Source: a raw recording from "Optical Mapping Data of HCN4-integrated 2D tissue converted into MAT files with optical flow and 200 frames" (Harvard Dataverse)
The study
The deposit holds 25 high-speed optical mapping recordings of cultured 2D cardiac tissue described as HCN4-integrated (HCN4 is a pacemaker channel), with computed optical flow, not shown here. The project README lists neonatal rat ventricular cardiomyocytes and calcium imaging; both are inferred to apply.

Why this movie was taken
It is one of many recordings, apparently made to map activity across the tissue; no specific purpose is given, and it was not chosen for what it shows. File-name code 3 is undocumented (perhaps dish or camera position); movies sharing a code are mostly repeats of one tissue. Single panel. Grey is the authors' normalised signal, brighter meaning higher intracellular calcium (inferred), at fixed contrast (-0.4 black to 1.0 white). It shows change over time, not anatomy or single cells; dark grey can be resting tissue or no tissue. The baseline was removed, apparently by a temporal high-pass filter, so darkening after a bright phase may be an artefact. A 3 x 3 pixel spatial filter is listed. Each of 300 frames averages two stored frames (201-800 of 4,000); 164 x 164 px enlarged 2x. Frame rate, scale, indicator, HCN4 cell location and any pacing or drug are unknown.

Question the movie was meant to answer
Does the calcium signal change during this excerpt and, if so, where, when and in what pattern?

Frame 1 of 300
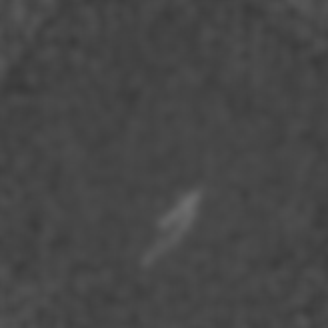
The system is a sheet of cultured heart muscle cells, probably neonatal rat ventricular cardiomyocytes, in which some cells are described as carrying the pacemaker channel HCN4. In heart muscle generally, an action potential opens L-type calcium channels, the entering calcium triggers release from the sarcoplasmic reticulum, and SERCA and the sodium-calcium exchanger then clear it. Gap junctions pass the depolarisation on, so coupled cells usually light up as a travelling wave. HCN4 carries an inward current at negative voltages that can push a cell toward threshold between beats, so the recording can probe where activity starts, whether it spreads and how regularly it returns.

At this moment most of the field is quiet: the calcium signal sits near baseline, which means resting cells or places with no tissue. The exception is a narrow, forked streak below the centre, where calcium is modestly raised. Its shape suggests a few elongated, aligned cells that are active before their neighbours. They could be the start of a wave that runs first along the cells' length, or a strand too weakly coupled to excite the rest. One frame cannot tell whether this calcium is rising or being cleared, nor whether these cells express HCN4; contraction-related motion could also contribute.

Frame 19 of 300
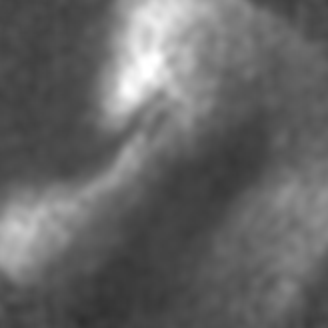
The sheet has fired a propagating wave, and the streak of cells seen in frame 1 was its early part. Their activity opened into a hollow, elongated ring that ran quickly along the streak's long axis and much more slowly across it. That anisotropy probably reflects aligned cells with better end-to-end coupling. One end of the ring ran out of view at the lower left by about frame 6 and the other reached the upper-right margin near frame 11, which left two fronts moving apart. The lower-right tissue filled inward from both ends and is now fading, while the other front still advances into quiet tissue toward the upper left.

Behind the fronts, calcium has returned to near baseline, consistent with SERCA and exchanger clearance; any dip below it may be the filter. The remaining front is uneven, strong at the top and lower left but thin, dim and lagging between them, with a dark gap beside the top segment. Conduction there is probably weak or delayed, through poor coupling or incomplete recovery. An HCN4-driven focus, pacing or re-entry could each have started the wave.

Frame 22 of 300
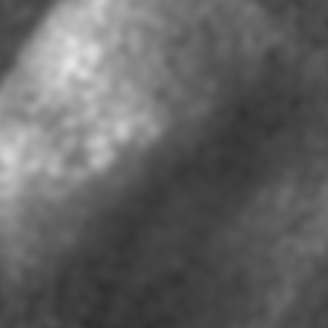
The front has now excited the tissue it had left behind, because its two strong arms spread around the weak middle segment and merged beyond it. The top arm advanced toward the upper left and down its flank while the lower-left arm moved up to meet it. The weak segment itself barely moved forward, and the dark gap shrank to a small island that then brightened too. Those cells were therefore late but excitable, which argues against lasting block or a hole in the sheet. Probably the weak segment delivered too little current to drive the cells ahead, and the flanking fronts supplied it.

Most of the remaining quiet area filled in the last step, as expected when fronts converge. The active zone now ends at a sharp, smooth line before the upper-left corner, probably the edge of the tissue or recorded area, where the wave would run out of cells to excite. Behind it, calcium keeps falling, and the lower-right wave has nearly faded.

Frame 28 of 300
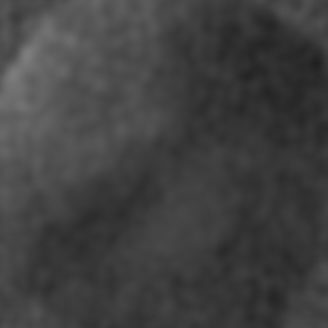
The wave has run out of tissue and the sheet is relaxing. The last cells to fire were those along the smooth upper-left border, where calcium peaked one to two frames after the fronts merged. The corner beyond never lit up, and the border stayed put as the signal faded, strengthening the reading of a tissue or recording edge. The signal at the border is strong, but the descending top arm was nearly as strong a few frames earlier, so the edge alone probably does not explain it. In both places the wave crosses quickly, so neighbouring cells fire almost together. A lack of downstream load at the edge, normalisation or contraction could also contribute.

Calcium then fell steeply and later more slowly, as expected when SERCA and the exchanger remove it. Decay followed firing order, so the border stays faintly raised while tissue nearer the origin is already dark. The upper-right tissue is now darker than the corner outside it, more likely filter undershoot than truly low calcium. The centre, which fired first, is already slightly lighter, probably leaving that undershoot. No front has turned back or re-entered so far.

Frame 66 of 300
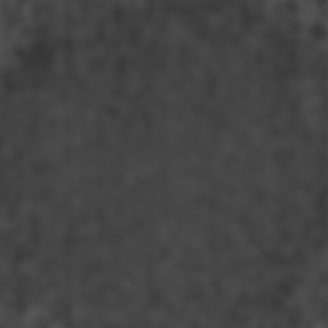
The sheet has finished its beat and is resting: calcium clearance reached the last-fired tissue by the upper-left border, and the signal is now nearly uniform at baseline. The dip below baseline swept outward in firing order, with the centre recovering first and the upper-left border turning darkest last, then fading over roughly the next 20 frames. The dip was deepest where the calcium signal had been especially strong, which fits filter undershoot better than truly low calcium, though relaxation-related motion could add to it.

While the sheet was dark, the upper-left, upper-right and lower-right corners stayed near baseline behind curved borders. The tissue is therefore probably a rounded sheet, and the wave ended at its real margin.

No new front has appeared, so sustained re-entry within this field is unlikely. The next beat should need a fresh trigger from a pacemaker focus, pacing or outside the view. HCN4 current could be depolarising cells now, but this calcium signal would not necessarily show it.

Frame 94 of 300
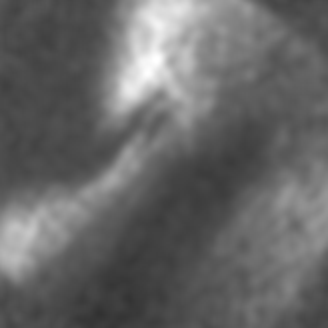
The sheet has fired a second beat from within the field. After full rest, calcium rose near frame 73 in a short streak below the centre, with no front arriving from elsewhere. This streak probably overlaps the start site of the first beat. Its signal is low, only about a seventh of the height reached at the upper-left margin in the first beat. The trigger is probably a fixed focus, such as HCN4-carrying cells reaching threshold or a pacing site; the movie cannot separate these. Re-entry now looks unlikely as the source.

Activity again ran fast along the streak's axis, opened into a narrow ring and split into two fronts. The lower-right wave is fading, while the upper-left one is strong at its ends and weak between, with the same dark gap beside its top arm. This pattern closely matches frame 19, and activated tissue is running about 75 frames behind the first beat throughout. Such repetition favours a lasting tissue feature, probably fibre alignment and locally poor coupling, over chance incomplete recovery, especially after so long a rest. The darkened centre again fits filter undershoot.

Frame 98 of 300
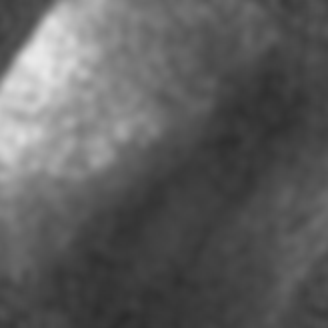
The sheet is finishing its second beat by the same detour as the first. The top arm advanced toward the upper-left margin and down beside the dark gap, while the lower-left arm spread up to meet it, closing the gap to a small island. By frame 97 the arms had joined around it, and the island brightened only in the last step. Those cells were probably excited from the flanks, because the weak segment behind them hardly advanced.

This delay returned at about the same point in the cycle, further favouring a fixed weakness in coupling or cell alignment. A patchy bright edge still lies along that line, where late-firing cells on the margin side meet tissue already clearing its calcium.

Calcium is now highest along the sharp upper-left margin, the last tissue reached, and the corner outside stays quiet. The lower-right wave has nearly faded, and no front has turned back.

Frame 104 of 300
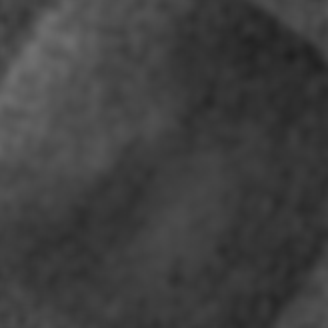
The sheet has completed its second wave and is relaxing again. The last strongly active cells lay along the upper-left margin: calcium peaked there around frame 99, then the bright zone shrank to a thin rim by frame 100, with its lower part fading sooner. This shows the wave running into the margin and ending there, and no front has turned back.

Calcium at the rim fell steeply until about frame 101 and more slowly after, again as expected of SERCA and exchanger clearance, though the filter can distort this shape. Tissue on the margin side of the weak line stays slightly raised while cells just behind it are dark, so the conduction delay carries over into relaxation.

The start region is already lighter, along its long axis, while the upper-right tissue is darkest against its quiet corner, probably filter undershoot. The sheet reached this state about 75 frames after frame 28, so recovery as well as activation repeats closely between these two beats.

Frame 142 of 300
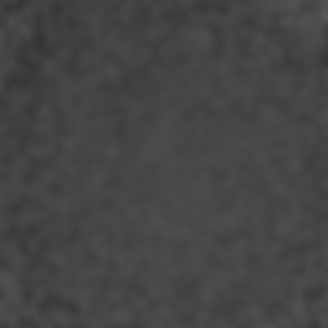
The sheet has cleared the calcium from its second beat and is resting again. The last raised tissue, near the upper-left margin, lost its signal by about frame 110. The dip below baseline then reached that margin, which was darkest around frame 115, and faded over the next 10 to 20 frames, while the start region had already recovered. By frame 142 the signal is nearly uniform. This outward order again tracks activation and fits filter undershoot. The corners beyond the curved borders stayed near baseline, supporting the rounded-sheet reading.

No new wave or returning front appeared, so the tissue seems to stay quiet between beats, although brief local calcium releases could be missed. The sheet was in this state about 75 frames earlier, near frame 66. If a regular pacemaker focus or pacing site drives it, the next beat should start below the centre around frame 148. Diastolic HCN4 current could be building toward that now, but this signal does not show it.

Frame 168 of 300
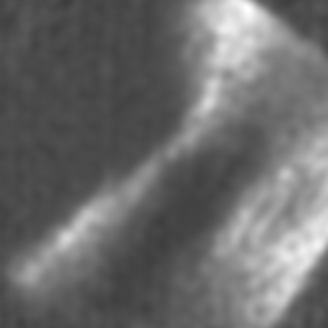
The sheet has fired its third beat. Calcium first rose around frame 149 in the same short streak below the centre, again after full rest and with no incoming front. Activated tissue is running about 77 frames behind the second beat, against 75 between the first two. The trigger therefore keeps its place but is not perfectly even. That fits a spontaneous focus somewhat better than strictly fixed-rate pacing, without showing that HCN4 cells drive it.

The narrow ring ran out along the long axis, broadening at its lower-left end by frame 159 and reaching the upper-right margin by 164. Its sideways edges stayed thin and slow until then. The lower-right tissue then filled to its margin within about four frames: excitation wrapped in from both ends around a quiet pocket, which closed at 167 to 168. Fine parallel streaks there follow the fast axis, supporting cell alignment, though signal texture is not anatomy.

The upper-left front is again strong at its ends and weak between. Wide axial fronts probably deliver more current than the slow flanks. The start region has already darkened, and the upper-right tissue is beginning to clear calcium.

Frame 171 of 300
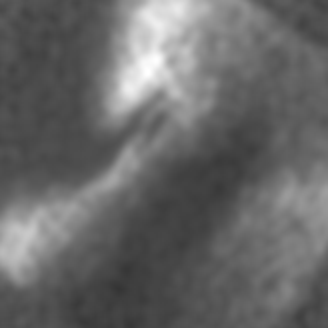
The third beat is taking the same detour, and these frames show how the gap forms. The top arm first spread toward the upper-left side. By frame 170 it was sending a tongue of excitation back down along the fast axis, ahead of the weak middle segment, which crept forward much more slowly. The unexcited cells between the two became a narrowing wedge.

The tongue's inner edge is sharp and parallel to the fast axis, as expected if cells pass current well end to end but poorly to their side neighbours. By frame 171 a faint strand of raised calcium splits the wedge lengthwise, so a few aligned cells there are probably firing before those beside them. This favours slow sideways conduction over a hole or lasting block.

The lower-left arm has reached the edge of the view and is widening toward the upper left. The lower-right tissue, bright at frame 168, has lost much of its signal, consistent with calcium clearance.

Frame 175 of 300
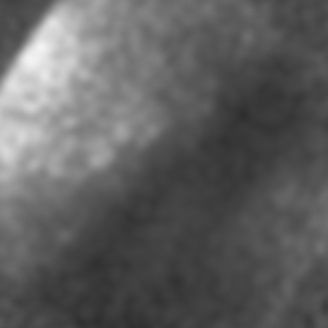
The third wave has closed its gap and reached the upper-left margin. The wedge shut like a zipper: the descending tongue met the weak segment near its upper end first, and the remaining quiet cells were pushed along the line toward the lower-left arm. By frame 174 the arms had joined around a small island, and by 175 it had mostly filled. Those cells were excitable, probably just reached late by sideways current. Where the fronts met, neither continued into the other's territory, as expected when the tissue behind each is refractory.

The sheet ahead filled quickly, mostly between frames 172 and 174, and calcium is now highest along the smooth margin, with the corner beyond still quiet. Late-firing cells form a patchy edge along the old line, beside tissue that has already cleared its calcium.

From the ring to the margin, tissue fired about 77 frames after its turn in the second beat, agreeing to within roughly a quarter of a frame across most of the sheet. Conduction time is therefore stable, and the lengthening from the earlier interval of about 75 frames arose at or near the trigger.

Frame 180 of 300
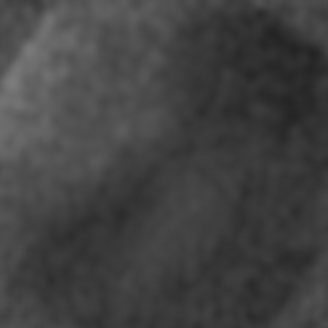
The third wave has ended at the upper-left margin, and the sheet is relaxing. The last cells fired between frames 175 and 176: calcium rose further in a narrowing strip along the border while tissue just inside it was already declining. The border peaked at 176, about 27 frames after the first faint rise near 149, against about 26 in the second beat.

Rim calcium then dropped steeply until about frame 179 and more slowly after, again consistent with SERCA and exchanger clearance. No front turned back, probably because the cells behind were still refractory.

The patchy late-firing edge has flattened, but tissue on its margin side stays slightly raised. The start region is lightening as an elongated band between darker flanks, so recovery retraces the fast axis of activation. The upper-right tissue has become darkest, against its quiet corner, as expected of filter undershoot. This third, closely matching relaxation strengthens the case for a stable conduction path.

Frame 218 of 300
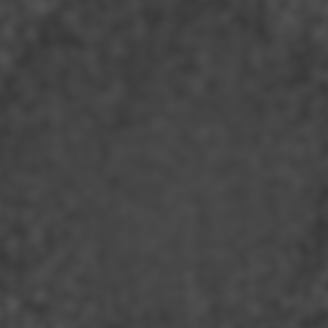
The sheet has cleared the calcium from its third beat and is resting. Tissue near the upper-left margin lost its raised signal by about frame 188, consistent with SERCA and exchanger clearance.

The dip below baseline again followed firing order. At frame 186 it was strong along the lower-right margin, which fired earlier, and in the upper central tissue near the delayed line, while the upper-left rim was still faintly raised. By 192 it was deepest at the upper-left margin, about 16 frames after calcium peaked there, the same lag as in the second beat. That dip had largely faded by 205, while the start region recovered first as a lighter band along the fast axis. Such a fixed lag fits filter undershoot following each transient, though relaxation-related motion is not excluded.

No returning front or new focus appears. With intervals of 75 to 77 frames so far, the fourth beat should begin below the centre near frame 224 to 226; any HCN4 current building toward it is not visible here.

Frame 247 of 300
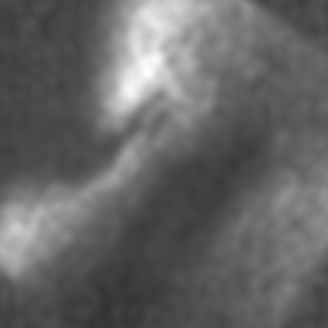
The sheet has fired its fourth beat: after full rest, the same streak of cells below the centre lit up faintly at frames 224 to 225, with no incoming front. Activated tissue is running about 76 frames behind the third beat, after gaps of 75 and 77. The trigger is nearly regular, though an HCN4-driven focus and pacing cannot be told apart from this alone.

Excitation ran along the fast axis unevenly. The streak first grew mainly toward the upper right, then the lower-left end overtook it. By frame 233 the lower-left end had gone about a quarter farther than the thin upper-right tip, was broadening and had reached the edge of view. The ring had opened there by 237, and the upper-right end reached the margin near 239. At 242 the lower-right cells were firing from both ends around a still-quiet pocket, as in the third beat. That tissue is now clearing its calcium.

The descending tongue, lagging middle segment and strand-split wedge closely match frame 171, 76 frames earlier. Cells this consistently late probably reflect fixed alignment and weak sideways coupling rather than chance.

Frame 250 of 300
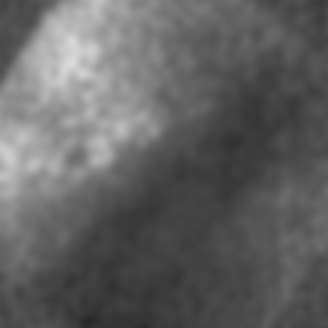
The fourth wave has closed its gap and run into the upper-left margin. The wedge again shut from its upper end: by frame 248 the descending tongue had nearly met the weak segment, leaving only small quiet pockets. By 249 the two arms had almost enclosed the last one, near the lower-left arm. That island is still dimmer at 250 but rising, so its cells are late rather than inexcitable.

The remaining margin-side tissue filled mostly between 249 and 250, with the front crossing the fast axis quickly. Slow sideways conduction is therefore not uniform across the sheet, as my earlier notes could suggest. Coupling may be poorest along the delayed line, while broad, converging fronts supply more current beyond it.

Calcium is highest just inside the margin, so the border cells have probably not yet peaked. Lower-right and upper-right tissue keeps clearing calcium. This stage resembles frames 174 to 175, still fitting a cycle near 76 frames.

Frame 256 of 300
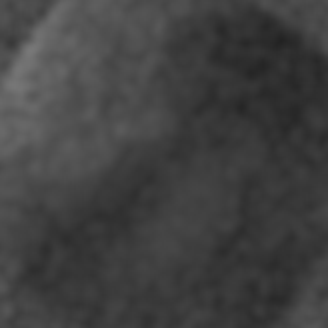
The fourth wave has ended at the upper-left margin, and the sheet is relaxing. The enclosed island filled by frame 251, so its cells were indeed late rather than inexcitable. Border cells peaked at 251 to 252, confirming that they had not yet fired fully at 250. The highest calcium shifted slightly down the border as the strip narrowed, so the last cells probably fired there. This peak falls about 76 frames after the third beat's, so timing at the end of the path is as regular as at the start.

Rim calcium fell steeply until about 254 and then more slowly, again consistent with SERCA and exchanger clearance. No front turned back, presumably because the cells behind were refractory.

Margin-side tissue stays slightly raised beyond the delayed line. The start region is lightening along the fast axis, and the upper-right tissue is darkest against its quiet corner, probably filter undershoot. Four similar relaxations favour a stable path, with no visible sign of beat-to-beat alternation.

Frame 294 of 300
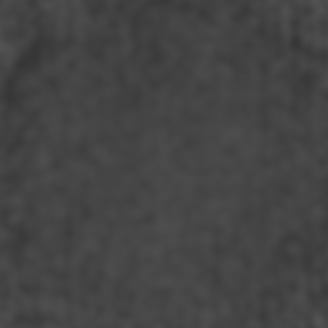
The sheet has cleared the calcium from its fourth beat and is resting, with no returning front or new focus. By about frame 263 the upper-left margin had lost its raised signal, consistent with SERCA and exchanger clearance, while the start region was already recovering as a lighter band along the fast axis. The dip below baseline was deepest at the margin around 268, some 16 frames after calcium peaked there, and had largely faded by 281. That repeated lag again fits filter undershoot, though relaxation-related motion remains possible.

The cells below the centre show no streak at frame 294. This is expected: first rises near 73, 149 and 224 to 225 put the fifth at roughly 300. Four beats thus share one start region, fast axis, delayed line and quiet interval, pointing to a nearly regular local trigger in a sheet with stable, uneven coupling. The three complete intervals, about 75.3, 77.0 and 75.7 frames, differ by more than the spread of the measurement, while conduction across the sheet takes the same time in each beat. The small variation therefore lies at or near the trigger. Whether HCN4-carrying cells or pacing supply it stays unresolved.

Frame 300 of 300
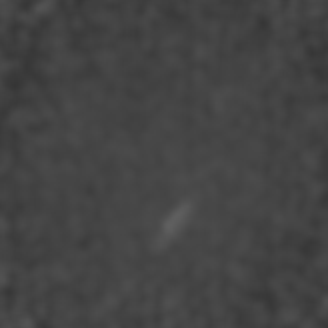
The sheet has started its fifth beat: after full rest, cells in the same start region below the centre are raising calcium again, with no incoming front. A faint spot at frames 297 to 298 becomes a weak streak by 299. By 300 the streak is brighter and longer, having grown along the fast axis, mainly toward the upper right, with little widening. A small group of aligned cells probably fires first and recruits end-to-end neighbours while sideways coupling passes less current.

This beat is about three frames early. Matched by stage, the streak at 300 looks like the fourth beat near 227, so the interval is about 73 frames, the shortest in the excerpt after roughly 75, 77 and 76. Such uneven timing at an unchanged site is expected of a spontaneous focus and would be unusual for fixed-rate pacing, although variable capture could also shift it. It does not show that HCN4 current is the cause.

The excerpt ends before a ring opens, so it shows four completed waves and a fifth initiation, whose spread is unseen.

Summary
Heart muscle cells in this sheet, probably neonatal rat ventricular, raise calcium when they fire and pass excitation to their neighbours, presumably through gap junctions. Calcium then falls, consistent with SERCA and sodium-calcium exchange. Each cycle began in a short streak of cells below the centre. Excitation ran fast along one axis and slowly across it, opening into a ring. Once its ends left the view or met the margin, two fronts remained. The lower-right tissue filled from both ends and faded. The upper-left front lagged at its middle, and its two arms enclosed and then excited the late cells before the wave ended at the margin.

The first wave, under way at frame 1, peaked at that margin at about 24. Later beats began near 73, 149 and 224 to 225, peaking at the margin near 99, 176 and 252. The sheet rested between beats; the darkening after each wave is probably filter undershoot, since it follows each local peak by about 15 frames and scales with its height. A fifth beat was starting at 297 to 300.

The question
Yes: the calcium signal changes strongly, as four completed waves and a fifth start. Intervals were about 75.3, 77.0, 75.7 and 73 frames. The movie answers where, when and in what pattern clearly, in frame units. The first start precedes frame 1; the others appear near 73, 149, 224 to 225 and 297. Split fronts appear at 19, 94, 168 and 247, gap closure at 21 to 22, 97 to 98, 172 to 175 and 248 to 251, and rest at 66, 142, 218 and 294. Frames 94 and 247 are nearly identical. Conduction time hardly changed between beats, so the variation lies at or near the trigger.

The cause is not proven. Uneven intervals fit a spontaneous focus better than fixed-rate pacing, but nothing shows that HCN4 drives it. Sustained re-entry within the view is unlikely. Without frame rate or scale, beat rate and conduction velocity cannot be given.

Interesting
1. The same upper-left cells fired late in every beat, and a faint active strand divided the unexcited wedge (171, 247). Local delay is certain; weak sideways coupling between aligned cells is a probable cause. Heart muscle has lower resistance along its cells than across them, and colliding fronts raise the available current (PMC4217357), which would fit the late fill from both arms. Staining connexin 43, N-cadherin and actin in the same dish, or mapping while pacing from the opposite side, would test this.

2. Three other recordings with this code (1216, 1224, 1228) show the same start region, ring and late line, but intervals of about 69 to 71, 76 to 83 and 77 to 83 frames. The earliest detected spot also sits slightly farther along the streak in them. A variable, slightly shifting trigger suggests a spontaneous focus; interbeat variation is known in spontaneously active neonatal rat monolayers (PMC4452796). Irregular pacing or capture is not excluded. Measuring intervals across all 4,000 stored frames, checking pacing records, locating HCN4 and applying ivabradine would help.

3. Peak signal followed local conduction speed. It was highest along the upper-left margin and in the descending top arm, low along the delayed line, and at the start site only about a seventh of the margin's. The margin is therefore not unique. Near-simultaneous firing where waves run fast, smaller or slower calcium release in the start cells, uneven dye loading, spatial averaging, normalisation or the filter could each contribute; confidence in any one is low. Unnormalised ratiometric calcium with voltage imaging, a contraction blocker and a changed pacing site would separate these.

